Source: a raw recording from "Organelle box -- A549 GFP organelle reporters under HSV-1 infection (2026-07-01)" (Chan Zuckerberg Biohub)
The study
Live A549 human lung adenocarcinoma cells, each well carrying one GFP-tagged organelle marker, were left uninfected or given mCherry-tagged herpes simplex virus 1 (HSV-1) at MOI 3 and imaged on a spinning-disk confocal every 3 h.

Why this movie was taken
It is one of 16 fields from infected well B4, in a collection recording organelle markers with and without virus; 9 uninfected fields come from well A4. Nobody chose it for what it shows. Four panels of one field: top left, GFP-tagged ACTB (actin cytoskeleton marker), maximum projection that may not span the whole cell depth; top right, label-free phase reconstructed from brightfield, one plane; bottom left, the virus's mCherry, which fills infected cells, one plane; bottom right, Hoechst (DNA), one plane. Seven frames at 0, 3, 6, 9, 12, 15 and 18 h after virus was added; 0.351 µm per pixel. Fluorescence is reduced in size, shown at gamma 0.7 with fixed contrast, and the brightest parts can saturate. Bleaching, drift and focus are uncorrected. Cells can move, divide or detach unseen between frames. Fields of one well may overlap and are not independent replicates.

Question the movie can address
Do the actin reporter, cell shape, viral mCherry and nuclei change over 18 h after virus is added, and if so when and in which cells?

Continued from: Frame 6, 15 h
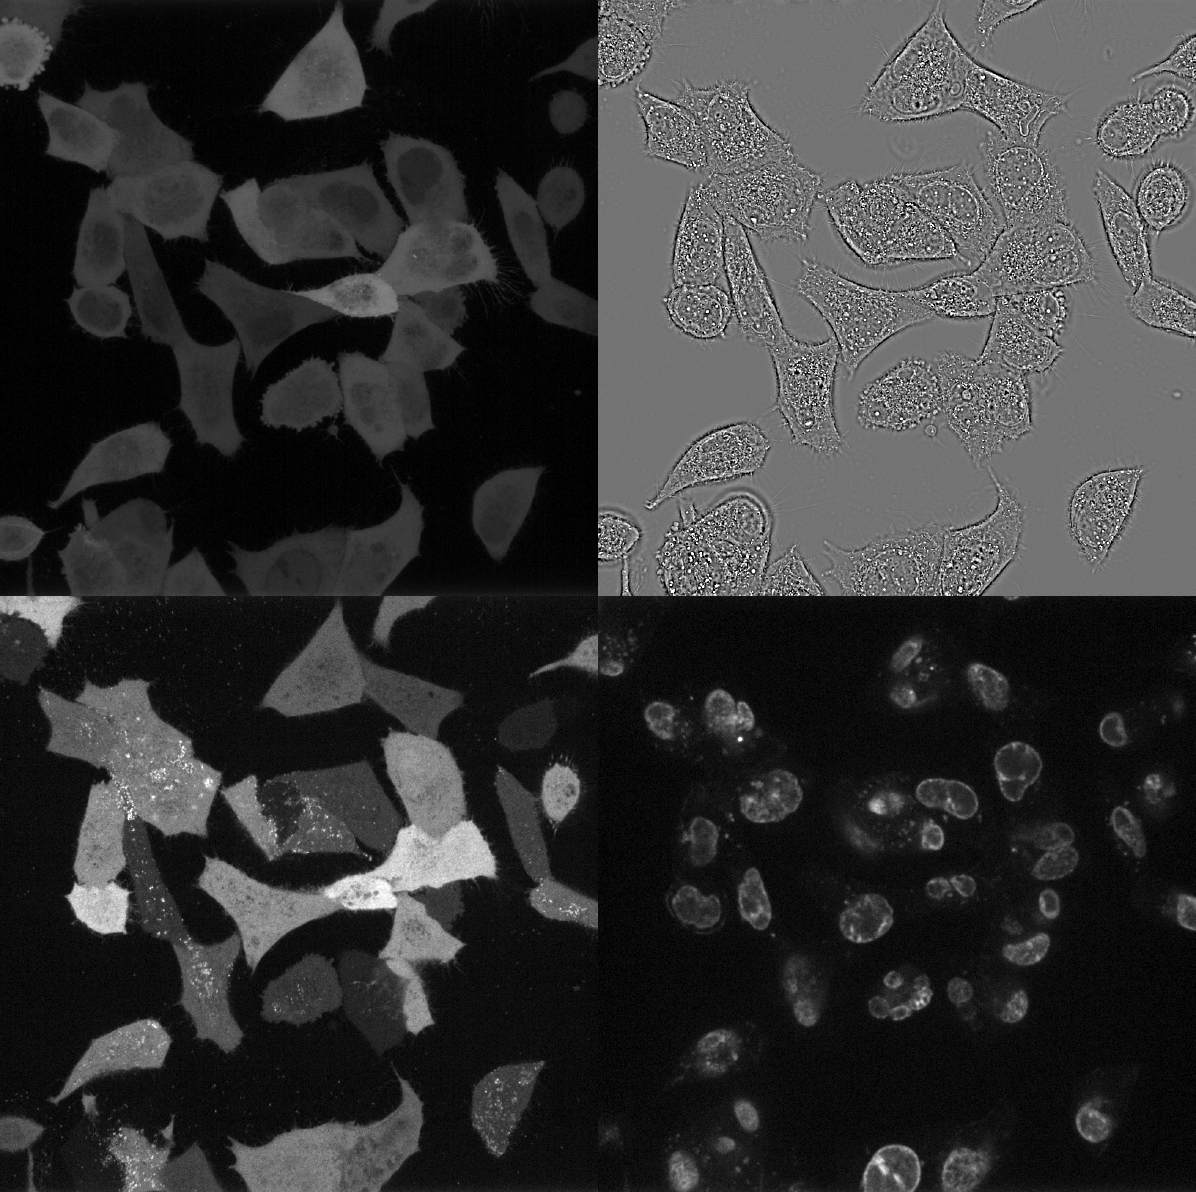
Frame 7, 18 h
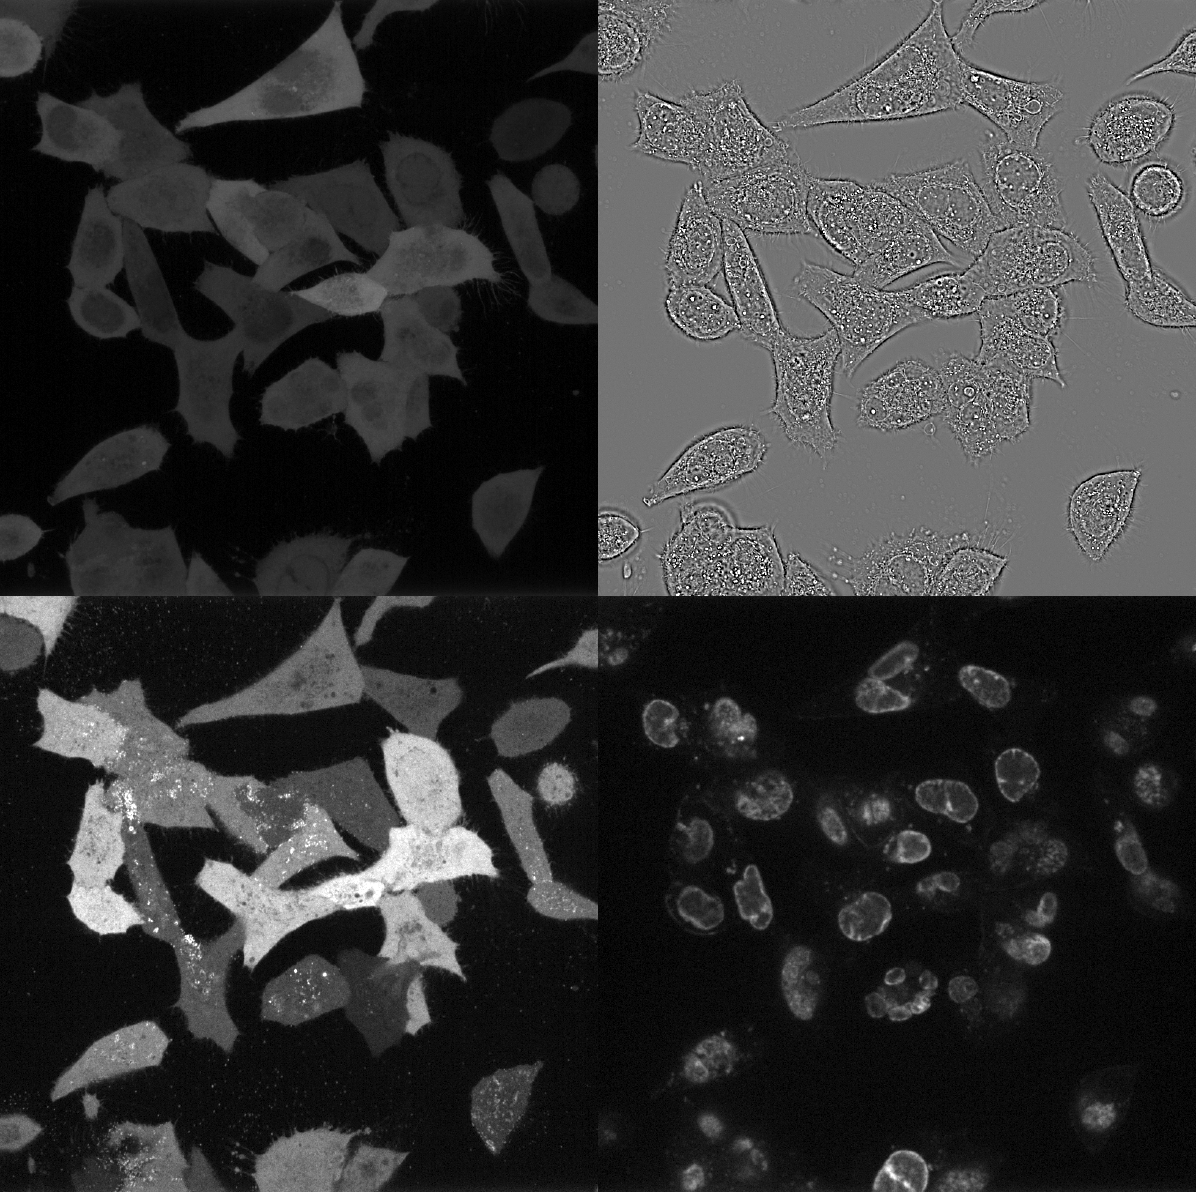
Viral protein keeps accumulating, but no longer in step: mCherry rises strongly in the upper-left corner cell of the left island, its elongated neighbour below, the central spread cell and the oval cell at the right of the island. The two larger upper-left cells have instead held nearly level since 12 h, so accumulation has probably plateaued in some early expressers. mCherry puncta form denser clusters at both ends of the elongated cell, where it meets neighbours, which fits vesicle or virus traffic toward contacts but does not show transfer.

The central nucleus now has a clearer chromatin rim, strengthening the replication-compartment reading. Most cells remain adherent: the top cell extends a long, tapered process, while the lower-edge pair retracts and leaves fibres. ACTB-GFP stays diffuse without collapse. At the upper right, the mCherry-positive cell that lacked ACTB-GFP and its round ACTB-GFP-positive neighbour have been replaced by one attached oval outline with both signals spread evenly through it and two Hoechst bodies. The two cells may have fused, or one may lie over the other; fusion is a guess from a 3 h gap. Late infection here therefore coexists with working adhesion and shape change in many cells, while early rounding remains unexplained.

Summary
A549 cells balance adhesion and spreading against cortical tension, and HSV-1 adds a viral expression programme. At 0 h most cells are spread in islands with textured nuclei and no mCherry. Many retract by 3 h. By 6 h many are round and tethered by fine, probably retraction, fibres, while only a few make faint mCherry. At 9 h retraction is deepest: ACTB-GFP-positive cells cover about 33% of the field, against 77% at the start. Viral expression is by then widespread but uneven, and bright-rimmed nuclei appear, as expected if replication compartments push host chromatin outward; in other cells the compartments enlarge and displace chromatin from about 6 to 11.5 h [PMC6832731]. The two round high-reporter cells have already re-spread. From 12 to 18 h many cells flatten and rejoin while mCherry rises in most, so viral expression and adhesion coexist, but cover recovers only to about 41%. The central spread cell links the steps: it is without clear mCherry at 9 h, expresses by 12 h, and has a chromatin rim by 15–18 h. Unequal timing probably reflects dose, entry time, cell state or later spread. ACTB-GFP stays mostly diffuse, so filament remodelling is largely hidden.

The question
Largely answered for timing, less so for cause. Viral mCherry is absent at 0 and 3 h, faint in a few cells at 6 h, detectable over about 70% of cell area at 9 h and nearly all by 15–18 h; uninfected fields stay at background. Nuclei change from textured to strongly rim-bright in many mCherry-positive cells (9–18 h), beyond the weaker rims of uninfected nuclei, although defocus hides others. Shape changes clearly, with retraction from 3 h to a maximum at 9 h and partial re-spreading by 12–18 h, but this does not track mCherry cell by cell. Two other fields of the infected well do the same (minimum cover 35–40%, little recovery), whereas three uninfected fields spread steadily to 90–100% cover. Retraction therefore goes with the inoculated well, though one well per condition cannot separate virus from inoculum or well effects. ACTB-GFP shows no collapse. Its median in cells falls by 30–43% in the infected fields against 8–17% in uninfected ones, so bleaching alone is an unlikely explanation; reduced host expression, loss or changed cell thickness remain possible.

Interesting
1. Rounding begins before most mCherry appears, deepens as mCherry turns on, then partly reverses. It could be a response to virus entry or early genes, or to the inoculum. Re-adhesion has a candidate: the viral pUL7–pUL51 complex stabilises focal adhesions, and mutants lacking it round faster [PMC5215335]. The time course is clear, the cause uncertain. Compare mock and UV-inactivated inocula, imaged every few minutes.

2. At 15–18 h some cells, such as the elongated one, hold many mCherry puncta over modest diffuse signal, while the brightest cells look smoother; specks also appear in cell-free areas. Puncta could be lysosomes storing acid-resistant mCherry, vesicles or viral assemblies; the specks could be released material. The difference is moderately sure, since bright signal could mask puncta; their identity is unknown. Test with LAMP1, capsid and glycoprotein staining.

3. Bright Hoechst bars cross rim-bright nuclei from 12 to 18 h, at the lower edge and in two cells nearer the centre. Chromatin may be squeezed between expanding replication compartments; a nuclear fold is an alternative. Moderately likely. Test with z-stacks, ICP8 labelling and a viral polymerase inhibitor.

4. A central cell with condensed, probably mitotic DNA at 6 h is followed at the same place by a cell with several small nuclei that persist to 18 h as it slowly makes mCherry. Mitosis probably failed during infection; HSV-1 ICP0 is known to degrade centromere proteins [PMC3447814], but spontaneous error is possible. Test with chromosome and centromere labels at short intervals.

